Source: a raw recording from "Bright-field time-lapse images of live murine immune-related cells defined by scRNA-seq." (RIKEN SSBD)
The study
The depositors filmed single live mouse cells, then isolated each with an automated cell picker and assigned its type by single-cell RNA sequencing. One set covers three cell lines (T cell, leukemia, hematopoietic progenitor); the other covers primary blood CD4+ T, CD8+ T and B cells.

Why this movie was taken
It is one of many recordings in a collection linking label-free movies to sequenced cell types, and was not chosen for any event. It shows one cell assigned to the leukemia line; the file name suggests the three lines were imaged as a mixture. Any other cell in view is of unknown type. Greyscale bright field, one focal plane, 20x objective, no fluorescent marker; brightness is optical contrast and depends on focus. 30 frames, 1 min apart, 0 to 29 min. The field is a 32 x 32 µm crop, enlarged 4x to 0.08 µm per pixel, with fixed contrast and no averaging. The crop appears to be re-centred on the cell in each frame, so travel cannot be measured and surroundings may shift. No treatment or stimulus is recorded; medium, temperature and substrate are unknown.

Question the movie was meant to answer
What do the shape, outline and internal texture of this cell look like over 29 min, and do they change?

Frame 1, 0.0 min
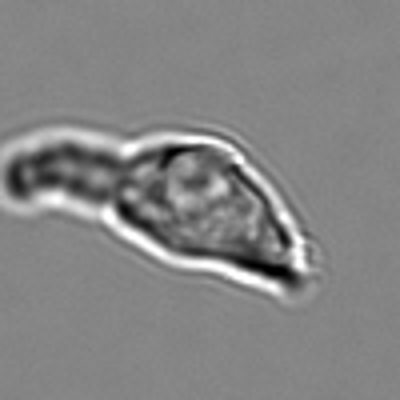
The system is a single mouse leukemia-line cell, a blood-lineage cell that would be nearly spherical at rest. Its shape is set by the actin-myosin cortex beneath the membrane, working against the stiff nucleus and any grip on the substrate. In other motile leukocytes, actin polymerisation pushes out a front while myosin contraction gathers the rear into a narrow tail, the uropod. With no label or recorded stimulus, this movie can test only whether the cell's unprompted shape and internal texture hold or change over 29 min.

The cell is already strongly polarised: it spans about 24 µm, with a tapered body roughly 16 µm long joined at a slight neck to a blunt process about 4 µm wide. The process is probably a uropod-like tail, and its softer detail suggests that it lies off the focal plane; a broad protrusion or an attached second cell is also possible. The opposite end narrows to an angular tip with a faint fringe, perhaps a thin membrane protrusion or an adhesion point. One frame cannot say which end leads.

Inside the body, a rounded region with a darker centre may be part of the nucleus with a nucleolus, or a vacuole, beside granular cytoplasm. The continuous, sharp outline shows no obvious blebbing or rupture, so the cell is probably alive.

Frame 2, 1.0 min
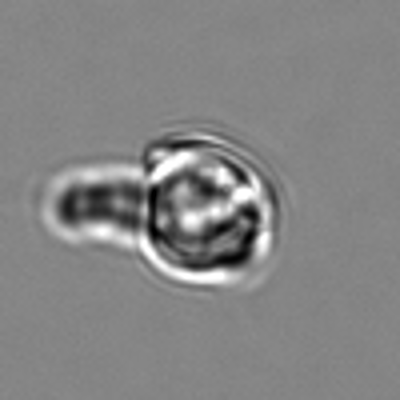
The cell hauls in its rear and rounds up within one minute: the body goes from about 16 µm long to a near-sphere 11-12 µm across. Measured against the fixed background texture, the tip of the blunt process moves about 6-7 µm toward the tapered end, whereas that end withdraws only 1-2 µm. The rounding therefore comes mainly from the back catching up. A likely cause is that the rear lost its grip, letting cortical myosin tension draw the cell together over a front that still held. The angular tip is gone, so it also yielded slightly. Mitotic rounding usually takes longer, so it is a poor fit.

The blunt process survives the move, slightly shorter but just as wide, and it trails the displacement, as a uropod would. However, the body's edge now runs sharply across its base, which keeps an overlapping or attached second cell possible. A small angular fold or bulge beside that junction may be slack membrane left as the body shortened.

The internal texture has become coarser and higher in contrast, probably because a rounder, thicker body refracts more strongly; the earlier nucleus-like region can no longer be traced with confidence.

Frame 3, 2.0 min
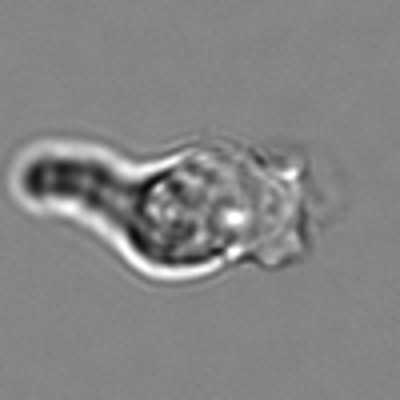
The cell has reversed its rounding and spread again. From the end opposite the process it now extends a thin sheet about 5 µm long and 9 µm wide, lengthening the whole cell from about 18 to 23 µm. The sheet's low contrast, angular corners and faint ruffle-like lines suggest a flat lamellipodium, probably driven by branched actin polymerisation. In other leukocytes, fronts can advance several micrometres per minute, so this speed is plausible. Against the fixed background the process tip stays within about 1 µm of where it was while this end advances about 6 µm, so this end is now the likelier front.

The process persists opposite the sheet, bent, and its outline now runs smoothly into the body through a neck. That favours a uropod over an attached second cell, although a dark arc still crosses its base. The fold beside the junction is gone, perhaps because spreading took up slack membrane.

The body's texture is finer and less contrasty, as expected if the cell has flattened. A bright spot near the sheet's base may be a refractile granule or vesicle.

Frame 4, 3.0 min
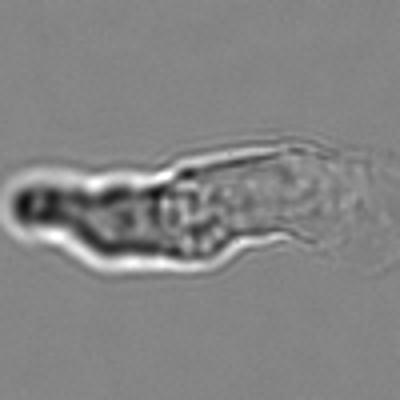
The cell stretches along its existing axis, lengthening from about 23 µm to at least 30 µm in one minute. At its front, the small angular sheet has become a much larger, very faint fan about 10 µm wide that runs to the edge of the crop. Its near-absent contrast suggests a thin lamellipodium, probably pushed out by branched actin while gripping the substrate.

Behind the fan, the body narrows from about 9 to 7 µm, and fine-grained, low-contrast cytoplasm now occupies its forward half, as if the contents have moved into and flattened within the spreading front. Coarser granules gather mid-cell, while the previous bright spot can no longer be identified.

The process stays thick and out of focus, but its neck has broadened into the body, leaving a shorter narrow tip. This shared, continuous outline further favours a uropod over an attached second cell. Myosin contraction at the rear may help drive material forward, though the uropod has not yet retracted, so the front is outpacing it.

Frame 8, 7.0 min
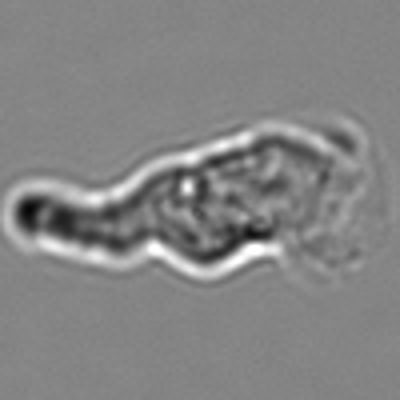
The cell takes its first clear step: its rear is drawn forward about 9 µm while its front withdraws and re-extends. By 4 min the broad faint fan has shrunk to a thin ruffled rim and the body is thicker and about 10 µm wide, as if actin support or grip at the front briefly failed. The tail tip then jumps about 8 µm forward between 4 and 5 min, slips back about 3 µm by 6 min and holds there at 7 min, measured against the fixed background. Myosin contraction probably releases and pulls the rear; in neutrophils, uropod retraction depends on RhoA and myosin (PMC3808352). A very faint strand lies behind the tail at 5-6 min, perhaps membrane still attached to the substrate.

The crop cuts off the front at 5-6 min, but the body flares to about 15 µm at 6 min, then is back near 10 µm. By 7 min a thin sheet is present again, with a raised corner lobe and ruffle-like lines, probably from renewed branched actin polymerisation.

The tail, about 10 µm long and 4-5 µm wide, persists through the step and tapers smoothly into the body, making an attached second cell unlikely; its neck-broadening at 3 min was temporary. A bright granule near the tail's base, seen at both 6 and 7 min, keeps its distance from the tail tip.

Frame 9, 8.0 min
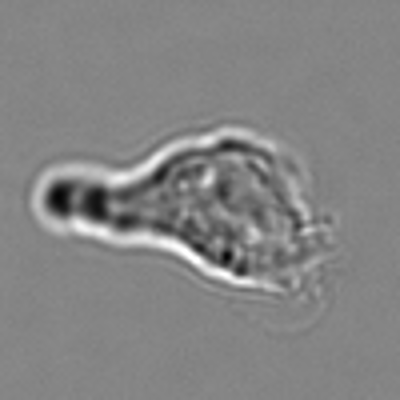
The cell shortens again, from about 29 to 24 µm, mainly by retracting its front. Much of the raised corner lobe and broad sheet has collapsed, leaving a slanted, ruffled edge with fine points, perhaps retraction fibres or folded membrane. A very faint rounded fringe lies beside the opposite front corner. If it is a thin lamellipodium rather than an optical fringe, actin-driven protrusion may be shifting to that side, steering the front.

The body thickens to about 11-12 µm wide, and its contents look more granular, as expected when retraction packs cytoplasm into a shorter space. The notch at the tail's base smooths out and the distinct tail shortens to about 7-8 µm. Yet the bright granule, if it is the same one now elongated, stays about 14 µm from the tail tip. The rear has therefore probably merged into a widening body rather than being hauled in, so the uropod remains while the front cycles.

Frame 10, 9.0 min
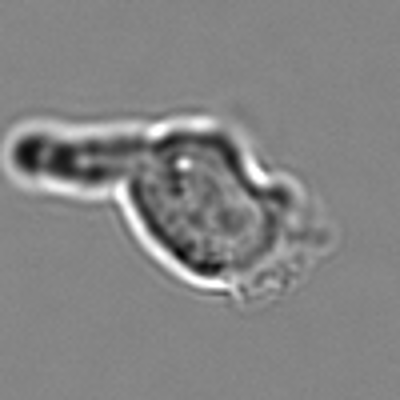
The cell bends and regroups: its main mass contracts into a compact ovoid, about 13 by 10 µm, turned roughly 45° from the tail axis. The turn is toward the corner where a faint fringe lay at 8 min. That fringe is no longer distinct, but a ruffled sheet a few micrometres deep now lies ahead of the body on that side, so the front has probably reoriented by uneven actin protrusion. Uneven grip or cortical contraction could also swing the body.

The tail is distinct again, about 10 µm long, with a sharp notch on one side of its base. The bright granule, now compact and near that base, is still about 14 µm from the tail tip. This suggests that the body has drawn in around the junction, re-exposing tail that had merged into it, rather than the tail growing outward.

At the front shoulder a rounded knob about 2 µm across appears, perhaps a small bleb or a folded ruffle left as the front edge withdrew.

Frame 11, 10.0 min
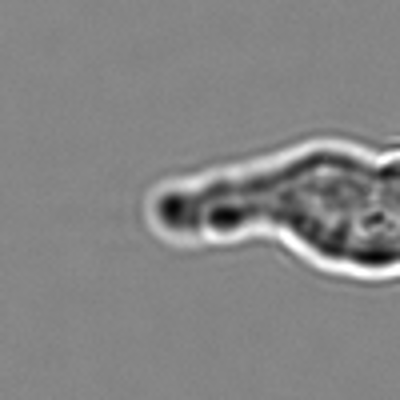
The cell straightens as its rear moves up: the tail tip advances about 6 µm against the fixed background in one minute, and the rear of the body swings back into line with it, undoing most of the 45° bend at 9 min. The sharp notch at the tail's base opens into a gentle taper, so cytoplasm probably redistributed through the junction as cortical tension pulled tail and body into one axis. The turn at 9 min therefore did not persist here as a bend, although the crop now cuts off the front, so its direction and any protrusion are unknown.

At least 20 µm of cell is visible, with the body about 9-10 µm wide. A shallow waist on one flank may mark a local contraction or the base of a new frontal lobe.

The tail is still about 10 µm long, so it travelled with the cell rather than being absorbed. It now has a rounded side bulge about 4 µm from its tip, perhaps from uneven myosin contraction, a small bleb or folded membrane. The compact bright granule can no longer be identified; a faint patch near its former distance is uncertain, and refocusing could hide it.

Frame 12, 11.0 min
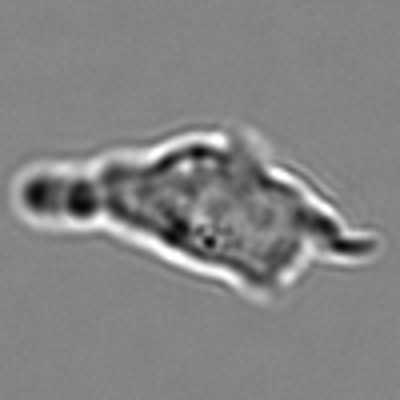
The cell's front, back in view, is no longer one broad sheet: one corner is drawn into a bent finger about 6 µm long and 1-2 µm wide, beside a blunt, squared-off edge. The finger was not seen at 9 min, but because the front was cropped at 10 min its growth was not captured. It could be a narrow actin-driven pseudopod, or a strand still gripping the substrate after the neighbouring sheet withdrew. Faint flaps at a flank and the other front corner are probably thin or out-of-focus ruffles, so protrusion seems split among several sites.

The flank waist probably persists near the base of this frontal lobe. The whole cell is about 29 µm long, with its body and tail still roughly aligned.

At the rear, granular cytoplasm widens the tail's base, shortening the distinct tail from about 10 to 7 µm. The side bulge now spans the tail as a second lobe, suggesting redistributed contents or uneven cortical contraction. The uropod-like end otherwise persists.

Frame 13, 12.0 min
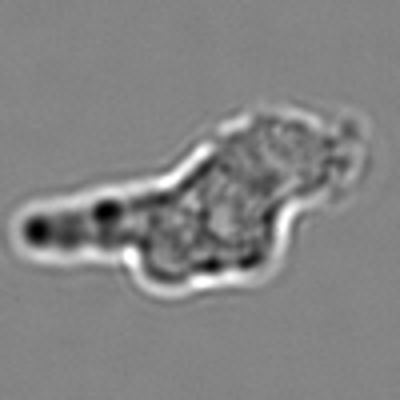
The cell consolidates its split front into one lobe, swings it to one side and keeps moving: tail tip and front both advance about 5 µm against the fixed background, so its length stays near 28 µm. A single broad lobe about 6-7 µm wide now projects from the shoulder that carried the faint flank flap. Its fine, low-contrast texture suggests cytoplasm thinned into a spreading, actin-driven front, and small knobs with a faint fringe at its tip are probably ruffles. The bent finger and squared-off edge seen at 11 min are gone. The place the finger tip reached is now bare, so at least its outer part withdrew rather than being filled by the advancing body.

On the opposite flank the rear body bulges and rounds, perhaps because cortical tension gathered the withdrawn corner, giving the cell a stepped outline.

A sharp notch again marks the tail's base, and the distinct tail lengthens from about 7 to 9 µm, so its boundary keeps shifting. The dark inner tail lobe now lies about 6 µm from the tip's, up from under 4 µm, and on one side, consistent with contents moving bodyward or a redistributed bulge.

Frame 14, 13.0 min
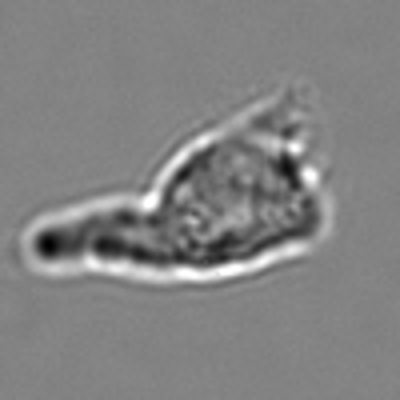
The cell pours its body into the broad frontal lobe and brings its rear up behind it. Against the fixed background the tail tip advances about 7 µm while the front gains about 2 µm, so the shortening from about 28 to 25 µm comes from the back, not from withdrawal of the lobe. The body's outer edge now lies about where the lobe's end lay a minute earlier. The rear bulge on the opposite flank flattens into one smooth curve, so its contents have probably moved into the lobe under cortical contraction, with the gripping lobe as the anchor. The body is now about 14 by 11 µm.

A thin, pointed sheet about 4-5 µm long extends sideways from the front corner on that side, beyond where the lobe reached at 12 min. This favours new, probably actin-driven protrusion over a remnant. Dense, refractile spots beside it suggest folded membrane.

The sharp notch at the tail's base switches flanks as the body swings across the tail axis. This supports a flexible junction within one cell rather than a fixed boundary. The tail persists at about 10 µm, with a broader base and a shallow indentation about 5 µm from its tip. The dark inner patch now lies on the opposite side and runs along that flank, so it probably reflects shifting thickness or contents, not a fixed structure.

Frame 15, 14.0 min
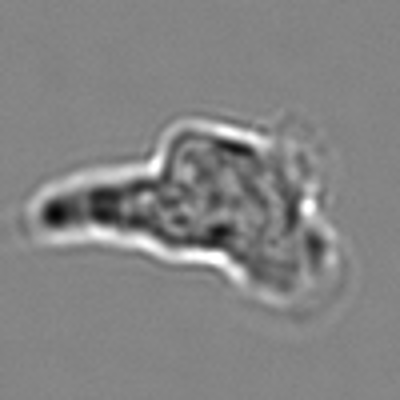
The cell advances bodily while shifting its front to the other side. Tail tip and front both move about 6-7 µm against the fixed background, so a total length near 25 µm reflects matched front and rear movement, not a stationary cell. The pointed sheet seen at 13 min has withdrawn to a faint, ruffled fringe, while a blunt lobe about 6-7 µm wide now bulges from the opposite front corner, onto ground that was bare a minute earlier. The lobe's fine, low-contrast texture suggests thin cytoplasm pushed into a new actin-driven protrusion, though contraction elsewhere could also have squeezed contents there. A compact refractile spot between the two sites probably marks folded membrane where the edge withdrew.

The flank behind the new lobe turns concave, and the opposite rear shoulder becomes squarer, giving the body a skewed outline.

The tail stays about 10 µm long, with its notch on the same flank. Its inner dark patch now spans the width, and granular texture reaches into its base, further evidence of shifting contents or thickness. The uropod-like rear therefore persists and follows while competing protrusions probably steer the front.

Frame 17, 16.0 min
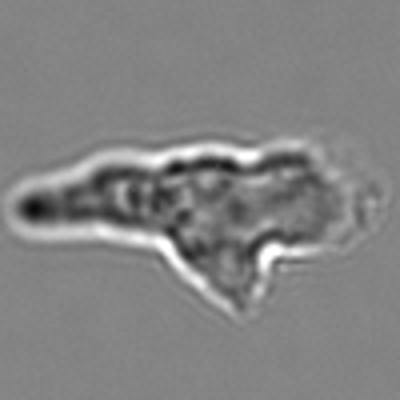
The cell drives its contents into the new lobe, then realigns its front with the tail, its rear advancing about 7 µm over the two minutes. By 15 min the notch at the tail's base has opened into a taper, the squared shoulder has rounded, and the body runs obliquely forward through a 7 µm waist into a front cut off by the crop. By 16 min a lobe about 7-8 µm wide points straight ahead, tipped by a faint ruffled fringe, and the cell is about 29 µm long. Its fine, low-contrast texture suggests flattened, actin-driven protrusion.

A pointed triangular spur about 5-6 µm deep now projects from the flank toward which the front leaned. Against the fixed background its tip lies within about 2 µm of the leaning front's outer edge a minute earlier. It is therefore more likely the part of that front that kept its grip while the rest swung away than a fresh side pseudopod; the sharp corner beside it marks where the two diverge.

The opposite flank flattens into shallow scallops, probably as contents move forward. The tail persists with a broader base. Its inner dark patch compacts about 6-7 µm from the tip's by 15 min, then disperses, so it is not a fixed structure.

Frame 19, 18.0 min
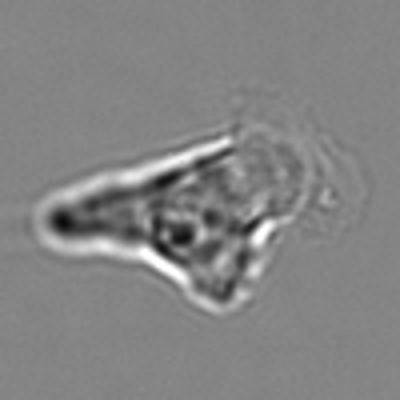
The cell runs another full contract-and-respread cycle in two minutes, this time from both ends. By 17 min the front withdraws about 4 µm and the tail tip advances about 4 µm, shortening the cell from about 29 to 21 µm and gathering it into a coarse-grained ovoid body about 14 by 11 µm; the flank spur is gone. A small fold at one front corner is probably slack membrane. Cortical myosin tension probably dominated once grip or actin support failed at the front.

By 18 min the cell re-extends to about 26 µm, almost entirely at the front while the tail holds. A faint, rounded lobe angles away from the former spur's side, with thin arcs a few micrometres beyond it that suggest a flat, ruffling lamellipodium, though some may be optical fringes. A blunt corner again projects from the spur's side, reaching within about 2 µm of where the spur's tip lay at 16 min. No spur is visible at 17 min, so it may be a new protrusion that regained the spot, or a thin attachment too faint to see that was filled again. The opposite flank is now straight, as if stretched taut between tail and front.

The tail survives, its notch reopening into a taper, and a faint strand is visible behind it at 18 min. A dark, bright-rimmed spot about 2 µm across near its base could be a vacuole, granule or nucleolus.

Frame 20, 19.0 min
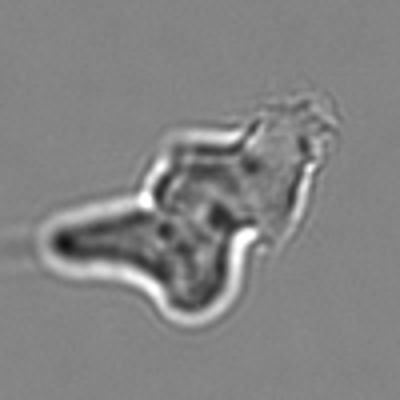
The cell commits its front to the side toward which it was leaning, stops advancing and turns the competing corner into a rounded side bulge. The faint frontal lobe has become a clearly bounded, low-contrast extension about 6 µm wide, swung further from the former spur's side and tipped by crumpled ruffles. This suggests a thin, probably actin-driven front that is still reorganising its edge.

The tail tip slides back about 2 µm against the fixed background, and a strand trails clearly behind it. The strand may be a tether of membrane that pulls the rear back when front grip weakens, although recoil of the cell alone could do the same.

The blunt corner smooths into a thick-rimmed bulge about 5 µm wide. It sits 2-3 µm closer to the tail tip, so it has drawn back about 5 µm over the substrate, probably as cortical tension rounds a protrusion that lost actin support or grip. A deep cleft separates it from the front. On the opposite flank, the taut edge gives way to a swollen shoulder and a sharp notch at the tail's base, consistent with cytoplasm pushed sideways at the flexible junction.

The tail persists at 8-9 µm. The bright-rimmed dark spot cannot be matched to the smaller spots now near its base, so a stable structure there remains unconfirmed.

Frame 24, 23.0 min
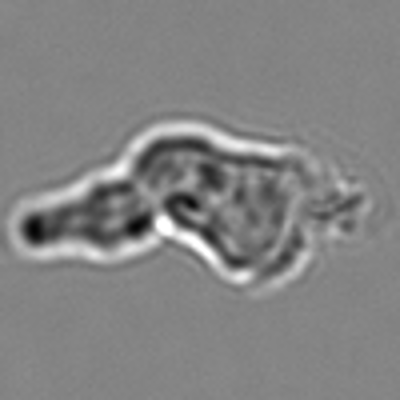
The cell stalls while its front points sideways, then moves off again as the front swings across the tail axis. At 20 min the front broadens to about 14 µm, nearly at right angles to the tail, while the side bulge shrinks to a 2-3 µm knob. By 21 min the knob has gone and the body has compacted, probably under cortical myosin tension, and the tail tip has slid back about 4 µm against the fixed background. A strand trails behind the tail at 20-21 min, so an elastic tether could be pulling it, though this is a guess. By 22 min the cell re-extends obliquely behind a faint, probably actin-driven fan, then arches toward the opposite side by 23 min, narrowing the fan to crumpled ruffles. Over these last two minutes the tail tip advances about 8-9 µm.

The sharp notch switches flanks with the turn, and a dark hook beside it suggests folded membrane. The tail survives, about 11 µm long as the notch re-forms. A pale line crosses its base when bent at 20 and 23 min but not at 22 min, so a crease is likelier than a cell boundary, though an attached cell is not excluded.

A bright-rimmed dark spot recurs in the body at 20-22 min, probably one vacuole or organelle, but its identity at 23 min is uncertain.

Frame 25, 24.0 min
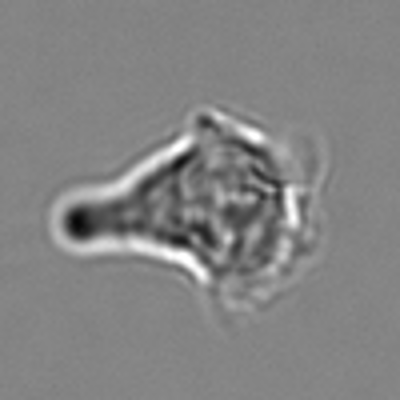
The cell hauls in its rear and spreads sideways into a broad wedge. The tail tip jumps about 7 µm forward in one minute against the fixed background while the front edge moves back by only about 1 µm, so the shortening from about 28 to 21 µm is almost all rear retraction. Loss of rear grip under myosin tension would explain so fast a step. The crumpled, narrow front is replaced by a faint, ruffled fan about 14 µm across and 2-4 µm deep around the front of the body, probably a broad lamellipodium rebuilt by branched actin that holds the front in place. A refractile band where fan meets body suggests a fold or step in thickness.

The arched flank becomes a straight edge ending in a pointed corner with a small dark knob, while the opposite flank curves inward. Taut edges like these would fit cortical tension pulling between the tail and gripped corners, though the knob could instead be folded membrane.

At the rear, the sharp notch, dark hook and pale line have gone. Granular cytoplasm now runs continuously into a funnel-shaped tail base, leaving about 5 µm of distinct tail, down from 11 µm. This strengthens the crease interpretation and a single-cell uropod, now drawn into the body at its base. The bright-rimmed spot cannot be identified among the coarser texture.

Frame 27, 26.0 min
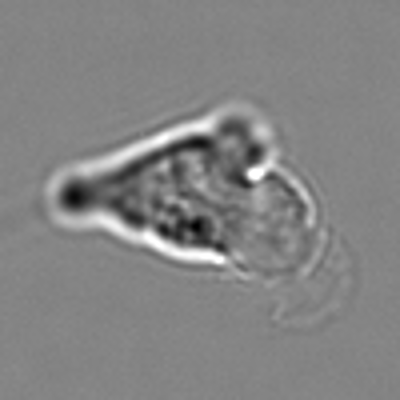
The cell withdraws its fan, rounds up, then steps forward behind a front turned to one side. By 25 min the broad fan is nearly gone, leaving small front-corner protrusions, and the pointed, taut corner has rounded off. The body gathers into a coarse-grained mass about 12 µm across, so cortical myosin tension probably overcame the failing front; about 7 µm of distinct tail is re-exposed and its tip slips back about 2 µm against the fixed background.

By 26 min a rounded, finely textured lobe about 8 µm wide extends obliquely, with a faint ruffled fan about 4 µm deep beyond it, and the rear follows by about 5-6 µm. The fan suggests actin-driven spreading, although contraction could also have squeezed cytoplasm into the lobe, as in a large bleb. Coarse dark granules stay behind, along one flank.

On the other side, a bulge 4-5 µm wide remains beside a refractile cleft. It is probably the losing front corner, rounded by tension as at 19 min. The distinct tail shortens to about 4 µm as the widening body absorbs its base; its thick, dark tip persists, with a faint strand still behind it, so the rear keeps its identity while the front switches.

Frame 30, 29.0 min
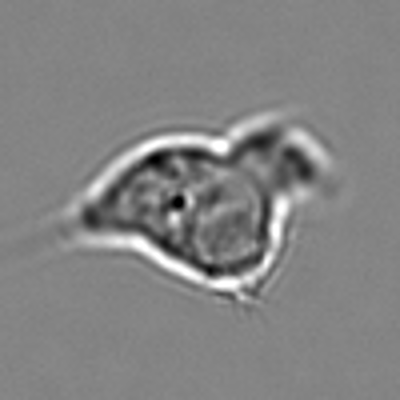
The cell runs one last contract-and-respread cycle, switches its front across the body and stops advancing. By 27 min the lobe, fan and side bulge have gone, shortening the cell from about 26 to 20 µm, with the tail tip moving up about 3 µm, probably as cortical myosin tension overcame protrusion. A spiky ruffle remains at one corner. By 28 min a pointed lobe about 5 µm long extends on the former bulge's side, and by 29 min it is blunt, bent and blurred. It was probably actin-driven, then lifted off the substrate. The opposite corner keeps fine points, perhaps retraction fibres. From 27 to 29 min the tail tip stays within about 1-2 µm of one place against the fixed background, so this lobe has not yet moved the cell.

The tail, mostly absorbed into the body by 29 min, trails a strand in all three frames, with a dark bead beside the tail tip at 28 min. It is probably a membrane tether still attached to the substrate. A compact dark spot stays 7-8 µm from the tail tip from 27 to 29 min, probably one granule or vacuole; the smoother rounded region ahead may be the nucleus.

Across 29 min the cell travels about 70 µm with its tail behind, and shape and texture change repeatedly while rear identity persists, without obvious division or lysis.

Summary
This leukemia-line cell behaves like a migrating leukocyte with an unstable front and a persistent rear. Measured against the fixed background texture, it travels about 70 µm in 29 min (net about 2.5 µm/min), front first with the tail behind. Crawling is the likeliest cause, though passive drift is not fully excluded. Travel is uneven: it averages nearly 5 µm/min from 9 to 17 min, the rear slides back about 6 µm from 18 to 21 min while the front points sideways, and the cell stalls again after 27 min.

Thin ruffled sheets and lobes, probably pushed out by branched actin, repeatedly spread and collapse. The cell also shortens in two ways, probably under cortical myosin tension. The rear is hauled in while the front largely holds (1, 13 and 24 min), or the front withdraws while the rear holds (8 min); at 17 min both ends close in. Length runs from about 24 µm at the start to at least 30 µm at 3 min and about 20 µm at the end.

The front also changes side: it swings to one flank at 12 min, passes to the opposite corner at 14 min, sits beside a losing side bulge at 19 min, and crosses the tail axis by 23 min. The tail, probably a uropod, bends, and its base repeatedly merges with the body and re-forms, yet it keeps its end of the cell until it is mostly absorbed by 29 min.

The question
The movie answers this partly. It clearly shows that shape and outline change from minute to minute, from tapered (0 min) to a funnel-shaped body with tail (8 min), stepped (12 min), forked (19 min) and compact (29 min). The rear stays recognisable throughout, and the changes accompany real displacement.

Texture also changes: spread fronts look fine-grained and faint, contracted bodies coarser. Thickness and focus probably cause much of this, so chemical or organelle changes cannot be inferred. Nucleus and granules cannot be followed reliably, and the crop hides the front at times (5-6, 10 and 15 min). One cell cannot show whether these features distinguish leukemia cells; other cells of this line in the collection range from nearly stationary to at least as mobile.

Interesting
1. The cell moves in steps: the front spreads, then the rear jumps 6-8 µm within a minute (0-1, 4-5, 12-13, 23-24 min). This suggests that rear release, not only protrusion, sets the pace; in neutrophils, tail retraction needs RhoA and myosin (PMC3808352). The steps show no clear period, although one-minute sampling over 29 min could miss a weak rhythm. Confidence is good for the steps and low for the mechanism. Faster uncropped imaging with myosin and adhesion reporters, then ROCK inhibition, would test it.

2. The front switches sides while the rear holds, with losing corners rounding into bulges (19 and 26 min). This suggests stable rear polarity with competing protrusions. In neutrophil-like cells, backs respond weakly to front signals and fronts are locally inhibited, which lets direction switch (PMC10553818). I am fairly confident of the pattern, not of its mechanism here. Rac and myosin reporters with an Arp2/3 inhibitor would test it.

3. A faint strand trails the tail repeatedly (5-6, 10, 15, 18-21 and 24-29 min), including while the rear slides back at 18-21 min. It is probably a membrane tether or retraction fibre, as other migrating cells leave behind (PMC9786993), and its recoil could pull the rear. Confidence is moderate that it belongs to the cell and low that it pulls. A membrane dye, z-stacks and laser cutting of the strand would test this.

